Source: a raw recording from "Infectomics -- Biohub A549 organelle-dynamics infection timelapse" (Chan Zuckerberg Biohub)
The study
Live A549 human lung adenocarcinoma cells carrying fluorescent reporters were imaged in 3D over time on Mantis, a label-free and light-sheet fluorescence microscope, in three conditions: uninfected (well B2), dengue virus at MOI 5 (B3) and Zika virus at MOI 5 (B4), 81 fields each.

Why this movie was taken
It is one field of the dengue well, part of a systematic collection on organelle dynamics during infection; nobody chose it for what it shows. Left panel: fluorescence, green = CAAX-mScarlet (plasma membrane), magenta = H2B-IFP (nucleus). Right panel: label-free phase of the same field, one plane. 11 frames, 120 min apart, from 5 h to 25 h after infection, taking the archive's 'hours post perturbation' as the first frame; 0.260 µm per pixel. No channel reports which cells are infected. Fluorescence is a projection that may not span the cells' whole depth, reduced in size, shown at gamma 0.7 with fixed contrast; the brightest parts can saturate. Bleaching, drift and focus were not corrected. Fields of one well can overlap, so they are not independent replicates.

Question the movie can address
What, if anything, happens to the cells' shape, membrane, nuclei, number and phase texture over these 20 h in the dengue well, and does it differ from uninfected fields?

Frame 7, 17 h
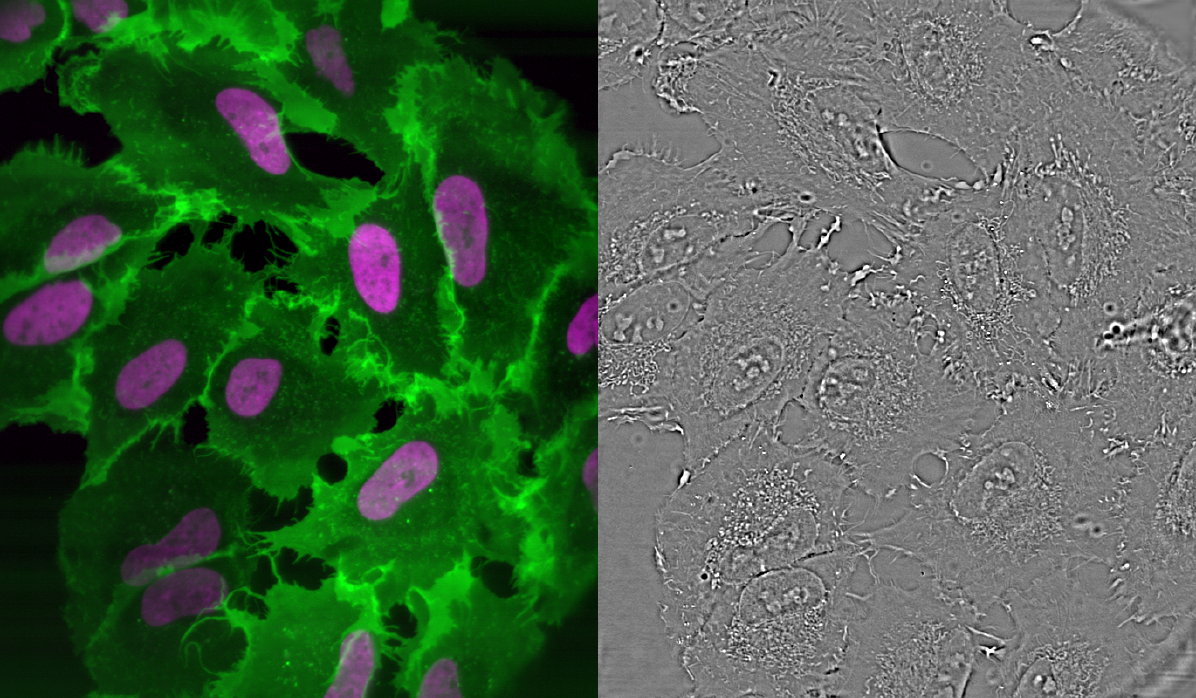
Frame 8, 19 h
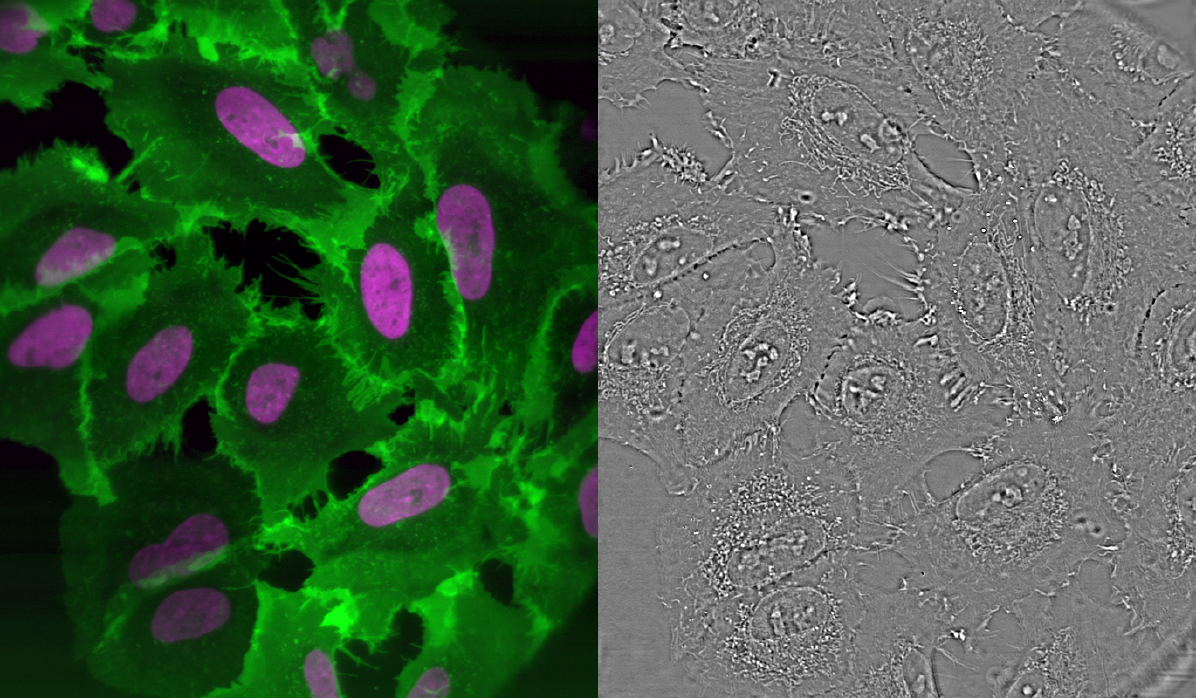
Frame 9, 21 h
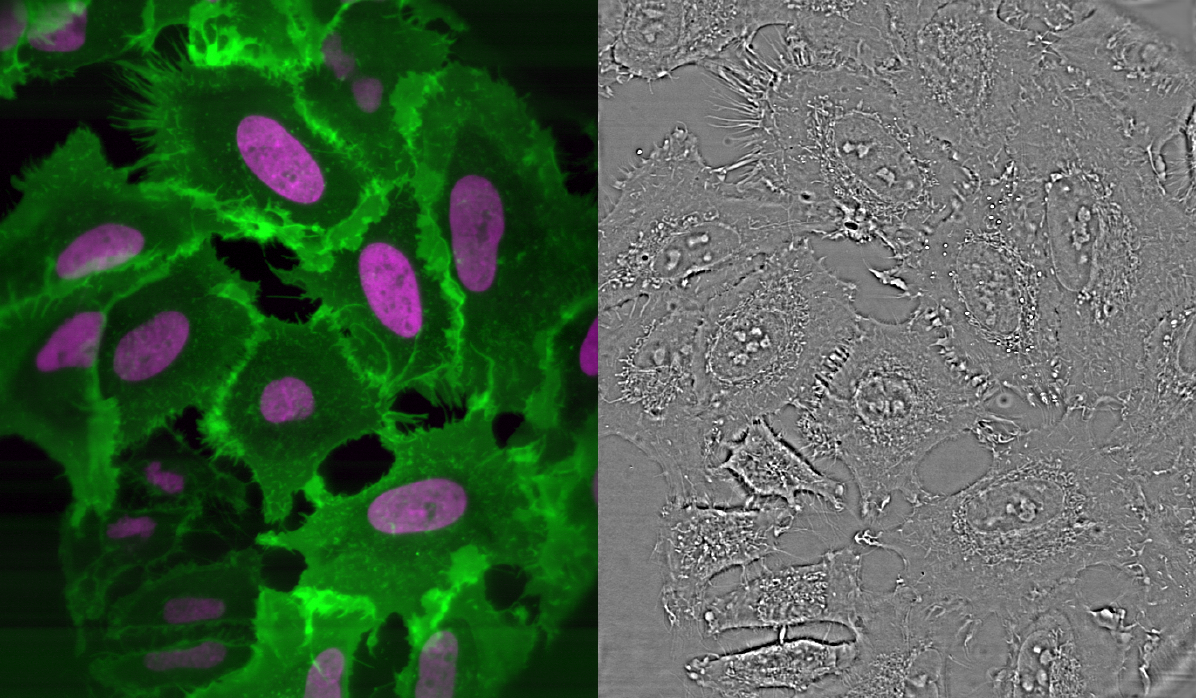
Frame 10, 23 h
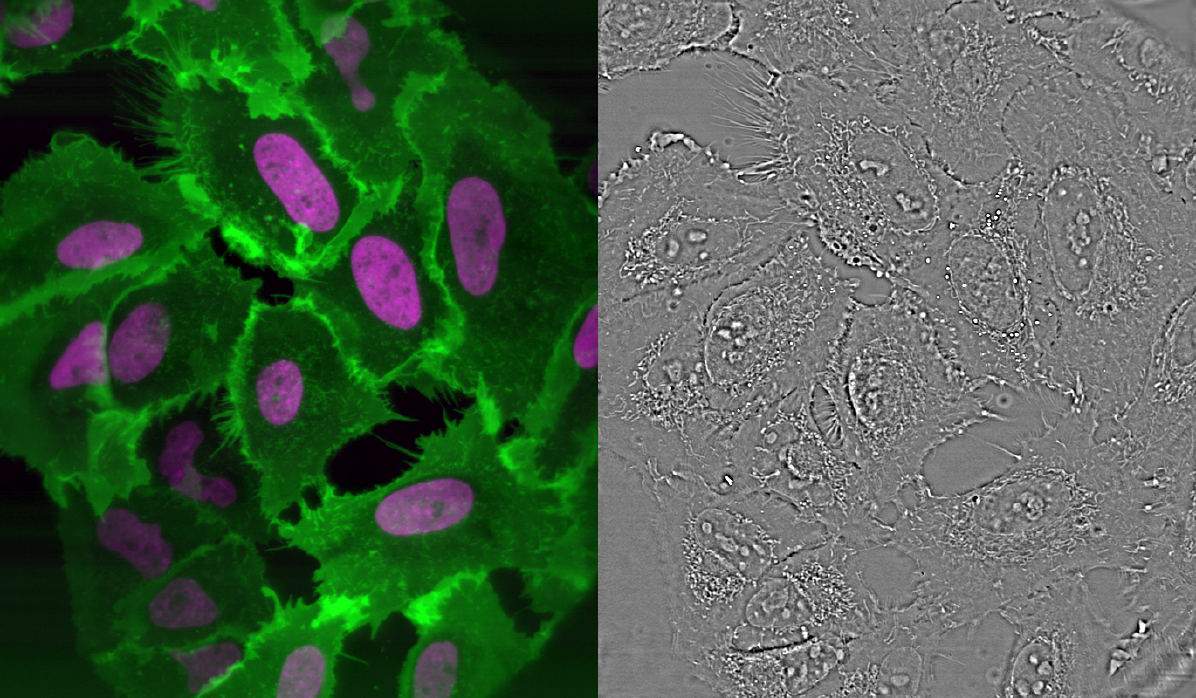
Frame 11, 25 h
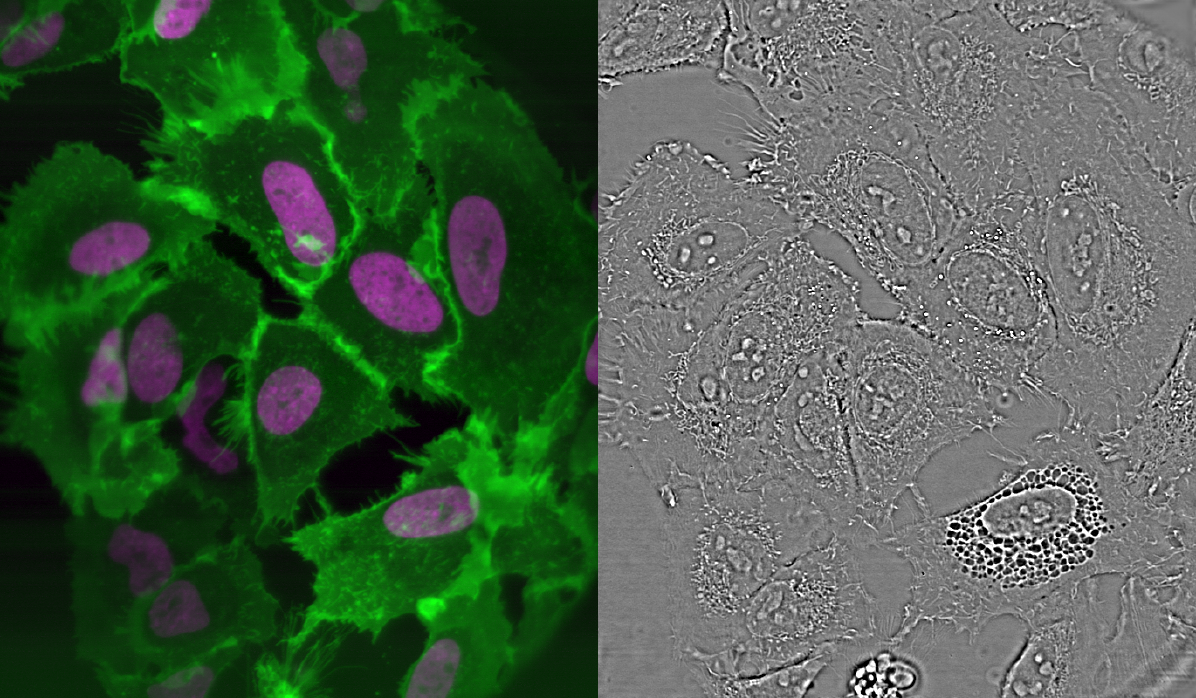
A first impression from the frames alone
Massive perinuclear vacuolation appears within one 2 h interval while the nucleus, nucleoli and ruffled edge persist. Seen: at 23 h the cytoplasm is granular in phase; at 25 h a dense foam of vacuoles surrounds an oval nucleus and the cell is still spread. From the notes, a second dengue field shows the same foam at 25 h, and the uninfected fields checked do not. Known: flaviviruses remodel ER and can provoke ER-stress or paraptosis-like vacuolation. Inference: a switch-like failure of organelle volume control, with no visible intermediate. A well-wide insult between 23 and 25 h, such as osmotic, light or medium change, would also explain onset in the same interval in two fields.

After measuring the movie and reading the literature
Cells in dengue well abruptly fill with vacuoles
In the dengue well, two spread lung cells in two of three fields viewed filled the space around the nucleus with fluid-looking bubbles between two images taken two hours apart; none did in two uninfected fields, a third probably uninfected field or one Zika field, but these counts are too small to show that dengue was the cause.

What cannot be said comes first: no infection, organelle or death marker exists here and each condition is one well, so cause and mechanism are untested. Two full foam cells in 2 of 3 dengue fields, against none in 3 uninfected or probably uninfected fields and 1 Zika field, is a small count (fields, p = 0.2 by hand).

The event itself is real. A spread A549 cell looks ordinary at 23 h: an oval nucleus with nucleoli in threadlike, granular cytoplasm. At 25 h that cytoplasm is a foam of roughly 150-200 faceted compartments, mostly 1-2 µm across and phase-dark. Perinuclear phase SD goes from 31 to 72, and the dark fraction from 7 to 28 %. The nucleus keeps its outline, though its area falls by 9 % and its phase texture rises. Neighbours are sharp and unaltered, and the phase image is a single plane, so projection, focus or splicing does not explain it; vacuoles in another plane earlier cannot be excluded.

The foam fills the organelle-rich zone and the membrane reporter does not outline it. I infer swelling of internal compartments, perhaps ER. The projection may have missed that depth.

In dengue field 007008 another cell is full foam at 25 h, one is partly vacuolated, and clear vacuoles cluster beside a corpse, a few already at 23 h. In the focal cell the dark fraction had crept from 2.9 to 7.0 % between 15 and 23 h. So 'switch-like, with no visible intermediate' goes too far: 2 h sampling hides the course. Field 000002 has only a suggestive cut-off cell. The ring score ranks the two full foam cells first of about 1150 repeated observations, with a Zika corpse close behind at 32.6 %.

I put dengue infection at about 45 %, an insult to this well at 27 % and rare spontaneous vacuolation or phototoxicity at 25 %. Normal neighbours and the 23 h vacuoles speak against a sudden common insult; the shared last interval and the empty Zika field speak against an infection effect. Death is not shown, as the movie ends.

The record has no paper. The nearest account I opened is a review of ER-derived vacuolation and paraptosis-like death with Zika (PMC6971992); dengue vacuolates blood monocytes at 24 h (PMC8121593). In a limited open search I found no report of this foam in dengue-infected A549. It is at most a new case of a known kind. The decisive test is to score all 243 fields blind for onset, with viral antigen, ER and endosome markers, minute-scale phase imaging and replicate wells.

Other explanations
(1) Insult to the well between 23 and 25 h (osmotic, temperature, pH, medium, light), about 0.27. For: both full cases share the last interval. Against: immediate neighbours normal, pale vacuoles by 23 h and a partial cell in 007008; none in the other wells opened, but an insult to B3 only with variable sensitivity is not excluded. (2) Spontaneous rare vacuolation or local phototoxicity, about 0.25. For: few cells affected, and 0 of roughly 39 control nuclei is compatible with a true rate of several percent. Against: none in control fields viewed or scored. (3) As the compartment, macropinosomes (methuosis), about 0.15: described in A549 with a drug (PMC9267113, abstract only); no CAAX rims, a weak negative. Endolysosomes or mitochondria remain open. (4) Lipid droplets, <0.03: should be phase-bright and round; these are dark and faceted, assuming bright means denser, as nucleoli are bright. (5) Efferocytosis: explains bright and dark bodies in 007008 from 17 h where a corpse breaks up and may contribute to the cluster there; not the focal cell, though a dead cell lies at the lower edge of main at 25 h. (6) Imaging artefact, <0.02.

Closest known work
Nearest opened: PMC6971992, a review that reports extensive ER-derived vacuoles and paraptosis-like death in Zika-infected cells by time-lapse and EM, sensitive to PI3K/Akt inhibition and not to zVAD. Same: massive cytoplasmic vacuolation with a flavivirus. Differs: Zika, organelle origin shown; the passages read do not report dengue in A549. Its source, Monel et al. 2017 EMBO J (PMC5470047), was tried and is not in the open collection. PMC8121593 (opened): dengue in whole blood, vacuolated monocytes 82.5 % v. 24.1 % mock at 24 h, tied to TNF-alpha. Same: dengue, about 24 h. Differs: fixed stained blood phagocytes, no live onset. Not opened, openings only: PMC9267113 (jaspine B vacuolation and methuosis in A549 without virus), PMC7873879 (ion/Ca2+ imbalance in paraptosis), PMC10476378 and PMC5829438 (dengue cytopathic effect in other cells). Left as new: live label-free capture of the foam in A549 in a dengue well, if it is dengue-caused.

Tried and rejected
First blob counter: strict shape rules found only 15 vacuoles in the obvious foam, so not used to compare fields; replaced by watershed (199) and a ring dark-pixel score. The score cut at 18 % also flags corpses and granular cells in dengue 007008 (20) and Zika (15), plus 3 in main and 2 in uninfected 007005, so counts above it are not foam counts; I separated top scorers by eye, not blind. The partly vacuolated cell was not among the listed top scores, so absence elsewhere excludes full foam better than partial. Field-wide nuclear area fluctuates with cell composition (main 320, 256 µm² at 23, 25 h) and cannot test osmotic swelling. Acquisition order, light dose and field position could not be tested. view_frames refused other6, so it was read by script.

